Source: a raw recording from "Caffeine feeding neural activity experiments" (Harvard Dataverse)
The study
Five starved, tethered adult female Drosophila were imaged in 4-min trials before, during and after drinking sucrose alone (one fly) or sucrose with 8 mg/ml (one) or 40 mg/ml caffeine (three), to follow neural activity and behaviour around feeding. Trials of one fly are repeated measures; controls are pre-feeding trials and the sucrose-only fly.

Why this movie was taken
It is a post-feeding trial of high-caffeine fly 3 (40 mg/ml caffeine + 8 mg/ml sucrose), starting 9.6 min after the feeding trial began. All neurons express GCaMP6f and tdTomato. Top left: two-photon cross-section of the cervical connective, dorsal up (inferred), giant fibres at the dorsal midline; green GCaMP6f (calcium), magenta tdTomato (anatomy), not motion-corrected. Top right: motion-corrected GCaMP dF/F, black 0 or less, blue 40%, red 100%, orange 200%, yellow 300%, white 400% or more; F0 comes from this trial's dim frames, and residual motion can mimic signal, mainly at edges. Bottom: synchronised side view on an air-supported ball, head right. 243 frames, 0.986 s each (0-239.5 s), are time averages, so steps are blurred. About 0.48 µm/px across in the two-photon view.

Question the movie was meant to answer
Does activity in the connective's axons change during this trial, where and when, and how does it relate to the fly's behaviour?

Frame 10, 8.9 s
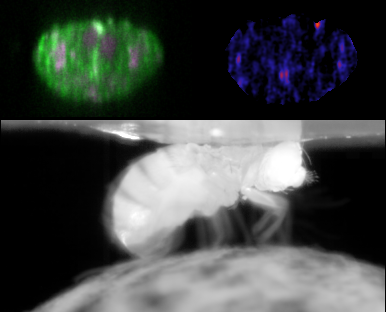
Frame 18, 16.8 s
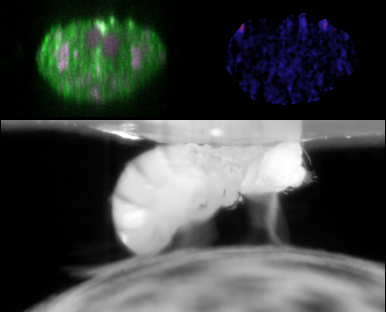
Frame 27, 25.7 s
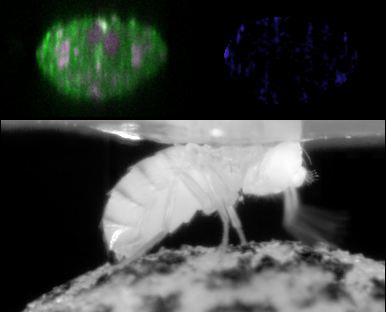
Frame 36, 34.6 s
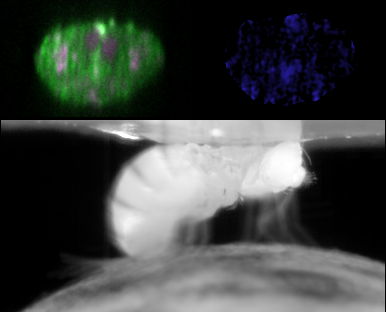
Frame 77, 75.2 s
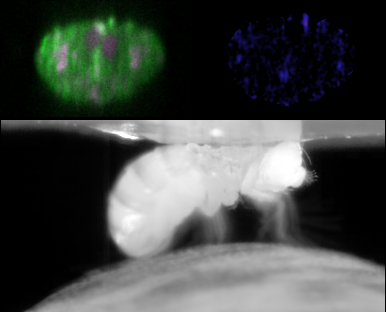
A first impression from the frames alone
A dorsal-edge profile flares largely out of step with the ventral and flank axons. Seen: it is strongest at 5.9, 19.8, 136.6, 150.4, 199.9 and 239.5 s, when the ventral focus is usually weak or diffuse, and is weak at 8.9, 95.0, 129.6, 143.5, 170.2, 204.9 and 211.8 s, when the ventral focus stands out. The alternation is incomplete: both are active at 88.1, 122.7 and 150.4 s. Earlier notes found GCaMP rising far more than tdTomato here. Inference: at least two movement channels, possibly for different gaits or directions, trade off in the connective.

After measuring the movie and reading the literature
Dorsal spot flares without strong ventral trade-off
In one moving fly, a bright spot at the top edge of the nerve bundle linking brain and nerve cord flared 21 times on its own schedule, but across all frames it did not take turns with a ventral pair of spots; a strong trade-off between them is unlikely, a weak one cannot be excluded.

Two tests this claim needs could not be run: relation to ball velocity (recorded by the authors, absent from the movie) and repetition in another trial of this fly. The decisive test that could be run, correlation within movement, came out against a trade-off.

The observed profile is genuine: a small dorsal-edge spot just right of the midline, resolved in both channels. At 11 flare frames its tracked GCaMP rises 0.70, tdTomato 0.19 and their ratio 0.43, so motion or focus contributes but does not explain it all. The quoted still frames are described correctly.

Using all frames, the alternation fades. There are 21 dorsal flares. The ventral pair is below its movement median at 13 of them, as chance predicts (P = 0.44). In 197 moving frames dorsal-ventral r is +0.06 (bootstrap -0.07 to +0.23), at every movement threshold tried. Correcting each region for its own tdTomato and for displacement makes it +0.41 to +0.50. The same measurement detects an injected 50% ventral suppression in 83% of runs but a 25% one in only 19%, so a strong trade-off is unlikely and a weak one is not excluded.

Some measurements go the other way. Flanks are below their movement median at 16 of 21 flares (P about 0.06); uncorrected raw green gives dorsal-flank -0.21; high states overlap 8 times against 12.2 expected (P = 0.08); removing global signal leaves a dorsal-flank residual of -0.23. The corrected dorsal-flank value varies from +0.03 to +0.22 with the ROI. The flank relation is therefore unsettled.

Could processing have made it? Partly. Stills pick frames. One-second averaging blurs order below about 1 s. The dF/F display sets negative values to black, and ventral and flank dF/F follow lateral displacement of the connective (ventral r = -0.67), which is larger at flares (1.55 vs 0.05 px). Displacement follows behaviour, so neural and optical parts cannot be separated. Ratio correlations can be inflated by shared red noise; the partial correlations avoid this division.

What remains seen is separate time courses: side-view frames predict ventral dF/F at 0.79, dorsal at 0.47 (tracked ratio 0.26). In 4 of 4 testable other movies (three flies) a dorsal profile is movement-linked and its coupling to ventral is positive, though not with matched cells.

Cause, cell identity and behaviour coded are untested. Diverse dorsal walking axons are already described by Aymanns et al. (PMC9605690). This is an ordinary example of that diversity in one fly.

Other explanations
1. Two movement channels that trade off (reader), about 0.08. For: flanks low at 16 of 21 flares (P about 0.06), raw green dorsal-flank -0.21, overlap 8 vs 12.2. Against: dorsal-ventral zero to positive, 50% suppression would usually be seen. A weak trade-off, or one with flanks only, remains possible.
2. Mostly motion/focus artefact at an edge, about 0.12. For: tdTomato rises with the flare (r = 0.58). Against: ratio +0.43 at flares; displacement does not predict the tracked ratio (0.00).
3. Separate direction- or turn-coding axons without trade-off, about 0.15, compatible with the best explanation. For: turn coding among walking axons is known. Against: yaw not measurable here; blur orientation shows nothing but was not validated as a turn detector; hindleg streaks track ventral (-0.58), not dorsal (+0.05).
4. Caffeine effect, under 0.03: sucrose fly has a movement-linked dorsal profile too.

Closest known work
PMC9605690 (Aymanns et al. 2022; opened) is nearest. Same: connective cross-section in behaving flies; walk-encoding axons throughout the dorsal connective, differing within walking along two directions on opposite sides, linked to turning. Differs: descending neurons only, measured ball rotation; here all neurons and one unilateral profile. Also reports ventral head-groom pairs (lateral, medial-ventral); the ventral signal here is near zero in still-ball frames. Left as new: only that one such profile in this fly flares independently of a ventral pair.
PMC9411199 (opened): source paper, slow caffeine waves, not this.
Abstract openings only: PMC10076225 (ascending axons report behavioural state); PMC12778575, PMC12279373 (steering descending types); PMC9518861 (two-channel motion correction).

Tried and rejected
Lagged trade-off: map r = 0.28-0.30 with ventral/flank leading 3 s, one of 13 lags; the same scan also reached -0.24 with ventral leading 6 s and -0.19 with dorsal leading 6 s for ventral, not corrected for 13 lags. After tdTomato/shift correction (all frames) the extremes are -0.15 and +0.48, the peak at lag 0. Ball-blur direction: |r| 0.17 or less, sensitivity not shown. Hindleg streak as a marker of dorsal flares: r = 0.05. Matching the profile across flies: not possible. Relation to ball velocity and same-fly replication, both asked for by the reader: cannot be run with these movies.

